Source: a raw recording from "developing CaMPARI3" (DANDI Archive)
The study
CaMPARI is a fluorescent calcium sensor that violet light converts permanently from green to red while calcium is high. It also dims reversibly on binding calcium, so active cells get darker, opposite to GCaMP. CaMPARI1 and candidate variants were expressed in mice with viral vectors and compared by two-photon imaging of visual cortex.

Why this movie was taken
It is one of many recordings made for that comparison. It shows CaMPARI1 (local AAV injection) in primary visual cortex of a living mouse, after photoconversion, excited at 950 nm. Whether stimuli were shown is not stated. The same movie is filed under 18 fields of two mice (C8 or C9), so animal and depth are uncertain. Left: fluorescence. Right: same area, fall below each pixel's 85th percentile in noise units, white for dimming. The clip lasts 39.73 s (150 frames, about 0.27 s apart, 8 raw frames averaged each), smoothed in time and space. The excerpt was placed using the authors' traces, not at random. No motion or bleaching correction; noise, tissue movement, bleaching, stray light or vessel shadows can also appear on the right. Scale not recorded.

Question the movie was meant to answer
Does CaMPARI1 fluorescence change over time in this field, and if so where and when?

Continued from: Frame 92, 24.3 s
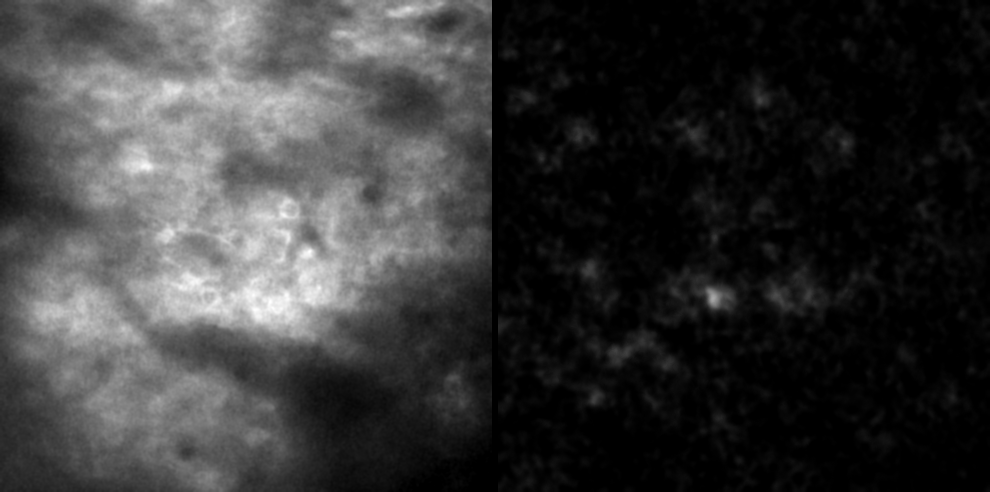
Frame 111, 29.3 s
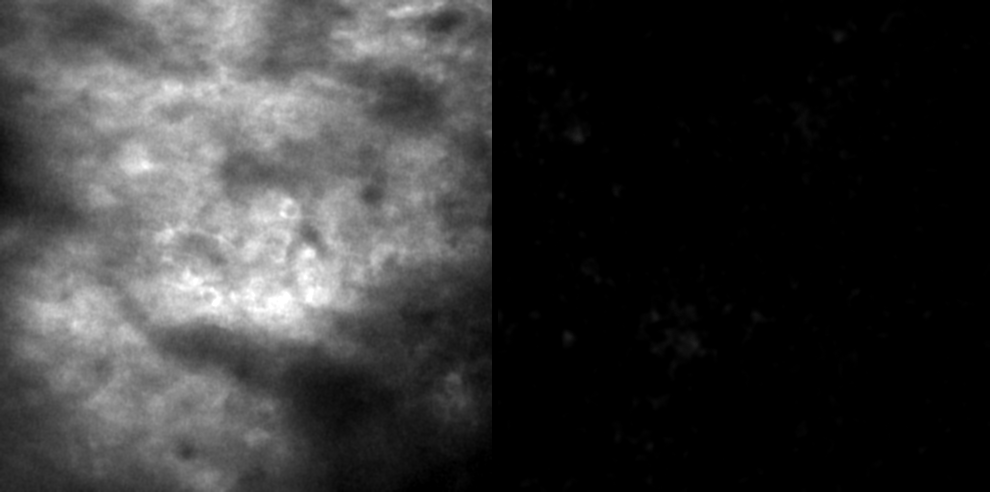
The second response ends as calcium is probably cleared from the last loaded cells or processes. The middle core fades in place to a faint trace by 25.9 s, still about 6% below its brightest, as do the neighbouring cluster and the arc below the shadow margin. The tissue where that cluster lay looks brighter by 29.3 s, and the bright crescent beside the small ring-like cell is visible again, as CaMPARI1 releasing calcium would produce.

A weaker, broader dimming then appears by 26.7 s, is strongest near 27.5 s at about 3% across the field, and is almost gone by 29.3 s. It could be a small bout of shared neuropil activity, but it recruits no strong compact sites, and the core dims only about as much as the field does. It centres on the deep shadow, which loses about 8%, and the neuropil just below, and its last remnant lies over the shadow itself. A brief vessel widening or slight movement therefore explains it at least as well as calcium.

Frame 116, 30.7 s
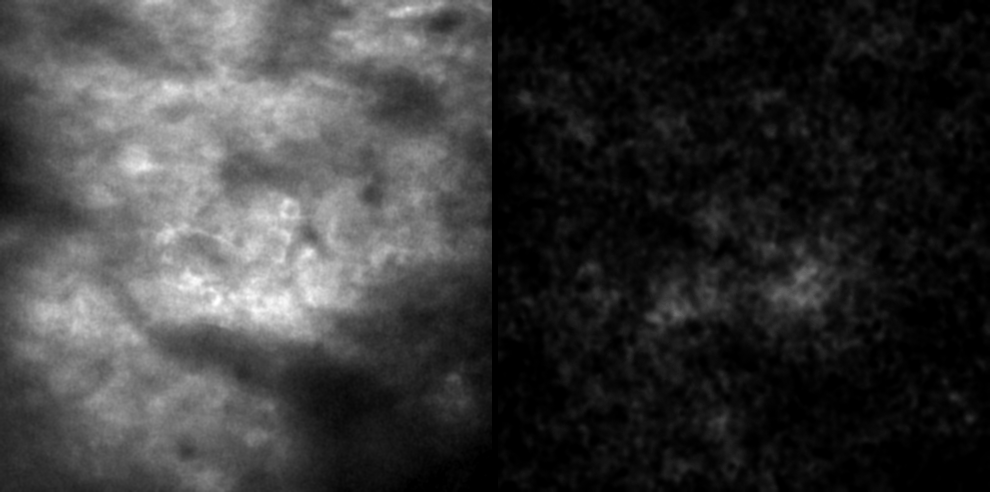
A third strong bout of shared calcium entry probably begins in the neuropil. Dimming stays near noise until 29.9 s, emerges at about 30.1 s and strengthens at each step to 30.7 s. Two clusters in the brightest neuropil lead, one around the small ring-like cell and one beside the large oval outline, roughly where the second response was strongest. Both are still diffuse, without compact cores, as in earlier onsets. The brightest neuropil loses about 6% and the darkest tissue 4%, so the bout is centred on the neuropil. The deep shadow had not fully recovered from its earlier dimming and darkens again with the field, so a vessel change may overlap.

Onsets near 5.9, 17.6 and 30.1 s are about 12 s apart. A repeating stimulus could set that pace: related V1 recordings with CaMPARI1 showed 4 s gratings followed by 4 or 8 s of grey (PMC9871923). So could spontaneous cortical rhythms or slow vessel oscillations, which in mouse cortex run at 0.05 to 0.25 Hz (PMC12361817).

A dark cleft beside the second cluster narrows slightly as its bright flanks dim, which calcium in the flanks could itself cause.

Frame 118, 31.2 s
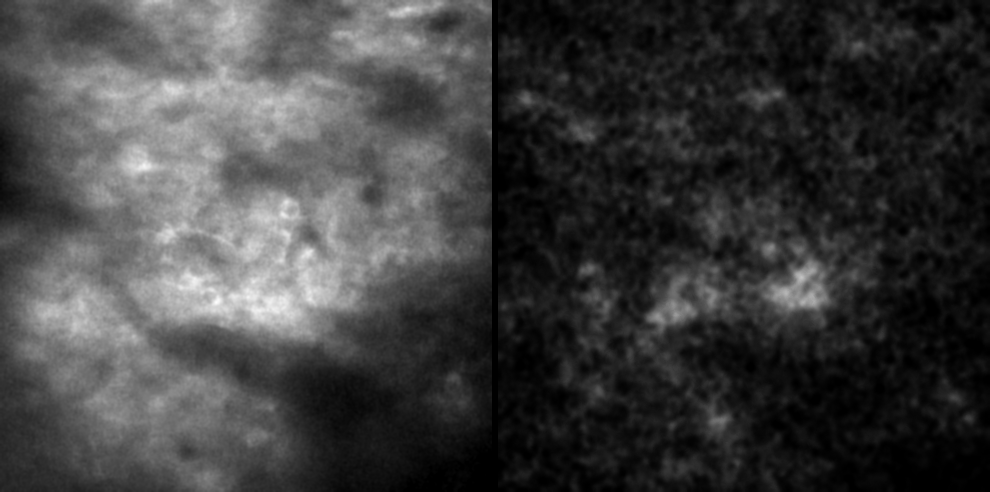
Calcium is probably still entering the neuropil, or CaMPARI1 is still catching up with it, so the third response keeps building about a second after it began. Dimming strengthens at 30.9 s and again at 31.2 s in the same places, making this one growing event. The cluster beside the large oval outline gains most, reaching about 15%, and a small separate spot appears next to it. The cluster around the small ring-like cell strengthens mainly on the side facing the shadow margin. Neither has a single compact core yet.

Activity probably also rises beyond these clusters: several patches well above the shadow margin and a spot below it become distinct, with a fainter haze of about 6% between them. The deep shadow loses about 8% of its dim light, so a vessel change may overlap the bout there, but widening of that one vessel cannot explain such scattered sites. The ring-like cells and the cleft keep their positions and change little in sharpness, so focus drift is unlikely to be driving this growth, though the clusters' edges near the shadow remain ambiguous.

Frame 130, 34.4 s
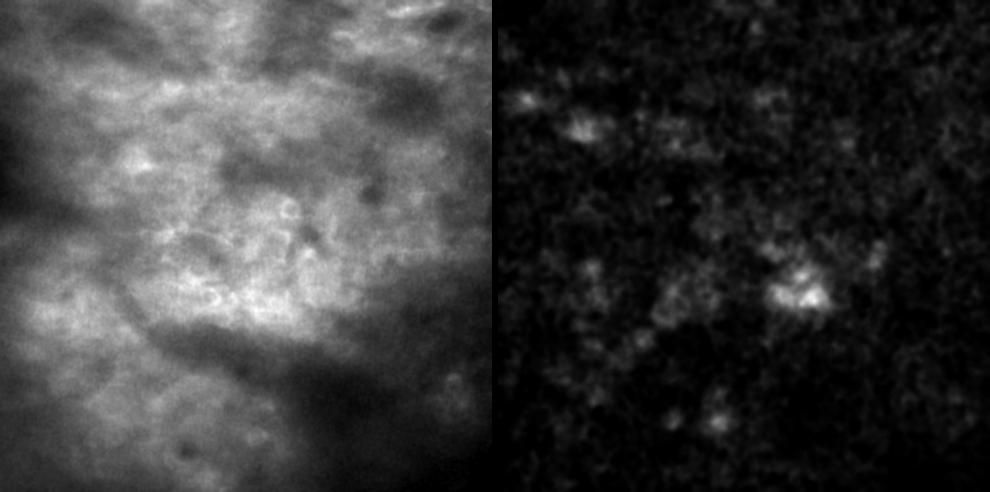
Calcium is probably being cleared from the fine neuropil while a few cells or groups of processes stay loaded, so the third response narrows as the first two did. The haze and the cluster around the small ring-like cell peak near 32.0 to 32.8 s, then fade. The cluster beside the large oval outline instead condenses into two or three adjoining compact cores, strongest at about 33.3 to 33.9 s, near 20%, and only starting to weaken by 34.4 s. A compact spot below the shadow margin follows a similar course, while two patches near the edge of the upper neuropil outlast their neighbours.

The dominant site has changed. The core at the small ring-like cell, which led the second response, forms again but more weakly, reaching about 16% near 32.0 s instead of 24%, and it fades before its neighbours. Shared sites recruited to different degrees fit variable neuronal activity better than one recurring laser or vessel change. The dark cleft beside the leading cluster looks smaller while its bright flanks are dim, so its shape says little about focus.

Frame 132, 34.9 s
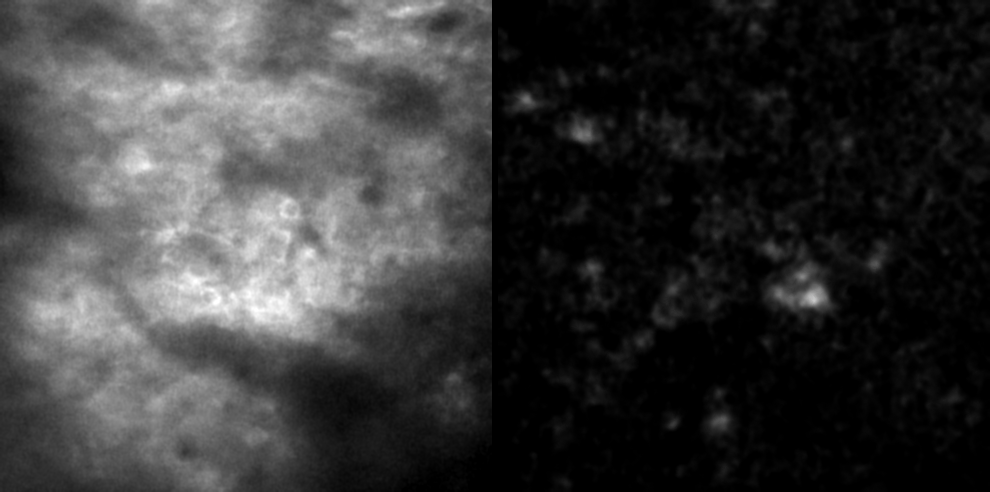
Calcium is probably now falling in the leading cells or processes as well as in the fine neuropil, so the third response is entering its shared recovery. Dimming drops at both steps to 34.9 s: the remaining haze nears noise, and the patches near the edge of the upper neuropil and the spot below the shadow margin weaken in place.

Within the cluster beside the large oval outline, the cores recover unevenly. The one nearest the outer flank of the bright neuropil stays strongest, while its two neighbours lose more. Such differences over a short distance suggest separate compartments with their own firing or clearance, although cores of one cell cannot be excluded. Beside the small ring-like cell, a faint curved remnant persists, perhaps a cell's cytoplasm or a process.

A general rise in collected light could contribute to so common a decline. The ring-like cells stay similarly sharp, and the dark cleft regains its length as its flanks brighten, so focus drift is unlikely to account for it.

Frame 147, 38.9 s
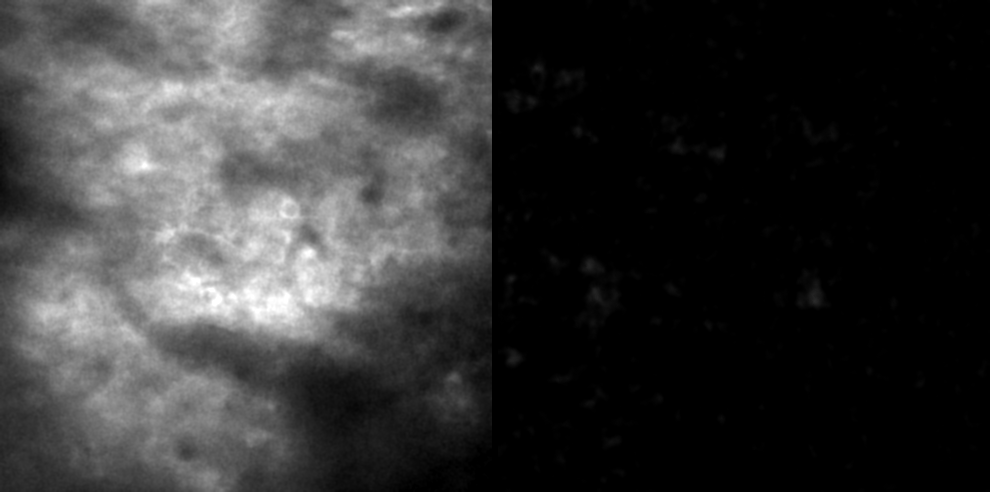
The third response ends as calcium is probably cleared from the last loaded cells or processes and leaves CaMPARI1. Most of the haze and the spot below the shadow margin fade by 36.3 s. Within the cluster beside the large oval outline, the neighbouring cores disappear first, while the core nearest the outer flank shrinks in place over about 4 s to a faint trace at 38.9 s. The tissue there now looks brighter, as calcium release should make it.

A faint, broad haze at 36.8 to 37.6 s, under 3% deep, recruits no strong sites and is too weak to count as another bout. A small pair of spots beside the thin vessel-like shadow outlasts most others, again leaving a vessel explanation open.

So this field probably shows three reversible responses about 12 s apart, with different local sites leading each. Fine detail stays equally sharp throughout, so focus drift is unlikely to explain them. The local sites favour neuronal calcium, but how much blood flow contributes to the broad haze remains unresolved.

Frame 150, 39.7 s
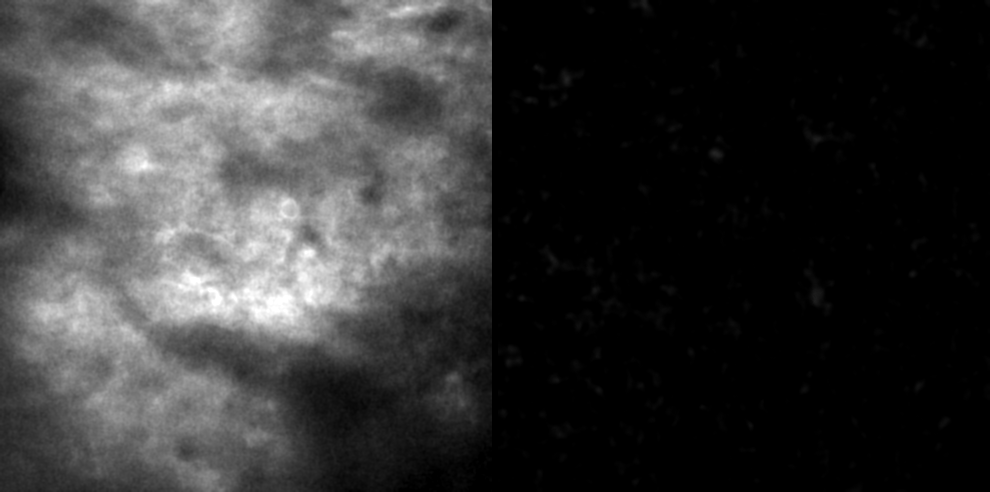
The neurons and neuropil end the clip close to their bright, low-calcium level, with calcium probably cleared from nearly all the processes that joined the third response. The pair of spots beside the thin vessel-like shadow breaks up and sinks toward noise by 39.5 s. The core at the outer flank of the bright neuropil leaves only a trace in place, and a tiny spot higher in the neuropil persists too weakly to interpret. The ring-like cells and dark cleft hold steady, so focus changes little here.

No fourth bout begins. At the earlier spacing it would be due near 42 s, after the clip ends, and two intervals cannot establish a rhythm. The patch fading at the start could be the tail of an earlier bout. The return to near-baseline after each response argues against bleaching as its cause. Reversible, site-specific dimming still favours calcium, but without stimulus times or motion correction its trigger, and any share from focus or vessels, remain unknown.

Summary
Visual cortex neurons carry CaMPARI1, which dims reversibly when calcium entering during firing binds it, and brightens again as calcium is cleared. The field starts near its bright, low-calcium level, with one compact patch recovering by 5.1 s. It then dims broadly three times. The first response starts near 5.9 s; its haze peaks near 8.0 s at about 7% and its local sites near 9.6 to 10.7 s, and it largely ends by 13.9 s. The second starts near 17.6 s, its haze peaks near 21.1 s at about 9%, it narrows to a core of about 24% on one side of a small ring-like cell by 22.1 s, and fades by about 25.9 s. The third starts near 30.1 s, condenses beside the large oval outline at 33.3 to 33.9 s, and is nearly gone by 38.9 s. Each time, diffuse neuropil dimming gives way to fixed local sites that recover later, probably somata or groups of processes that stay loaded with calcium longer; two sites in the first response dim as rings, as somata would. Weaker dips of 2 to 3% near 16.8, 27.5 and 37.1 s are ambiguous, and the one near 27.5 s centres on a vessel shadow. The clip ends near baseline.

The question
Yes, CaMPARI1 fluorescence changes, reversibly, in three main bouts: about 5.9 to 13.9 s, 17.6 to 25.9 s and 30.1 to 38.9 s. The haze covers the whole field. In the first bout tissue of every brightness loses a similar fraction; in the second and third the brightest neuropil loses most, with scattered sites above and below. The movie answers where and when clearly, but the cause only partly. The frame at 22.1 s shows the strong local sites, 30.7 s an early diffuse phase, and 13.9 and 39.7 s the return to near baseline. Ring-shaped and compact sites that recover separately favour calcium. Fine detail keeps its sharpness and the sideways shift with each bout is far too small to explain the strong sites, so focus and movement are weak explanations for them. Blood absorbing more light remains possible for the even haze: in mouse V1, gratings lower the fluorescence even of calcium-insensitive GFP (PMC12119086). Without stimulus times or a calcium-insensitive label, neither its share nor the trigger can be settled.

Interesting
1. The three onsets are about 12 s apart (11.7 and 12.5 s). A repeated stimulus, a spontaneous cortical rhythm or slow vessel oscillation could set this. Related V1 work with CaMPARI1 used 4 s gratings with 4 or 8 s of grey, so 8 or 12 s cycles (PMC9871923). A 12 s cycle would fit these onsets, yet this recording's full length of about 320 s would equal forty 8 s cycles. Confidence in the spacing is moderate, but low that it is a true rhythm. Longer recordings with stimulus times, pupil size and running speed, plus darkness controls, would test it.

2. Different sites lead each bout: the streak at the shadow margin leads the first, and the ring-like cell's core dominates the second but re-forms only weakly (about 16%) in the third. Neurons may be recruited variably, or respond to different stimuli. Confidence is moderate. Motion-corrected traces over repeated trials, with a sparse structural label to separate somata from crossing processes, would test it.

3. Some dimming follows shadow margins, notably the streak, which repeats the patch active at the start, and the lingering patch beside the thin vessel-like shadow. This could be vessel dilation following activity, or processes lying there; the deep shadow does not measurably widen during the three bouts, which weakens the vessel reading. Confidence is low. Imaging a vessel dye together with a calcium-insensitive fluorophore would separate blood flow and focus from calcium.

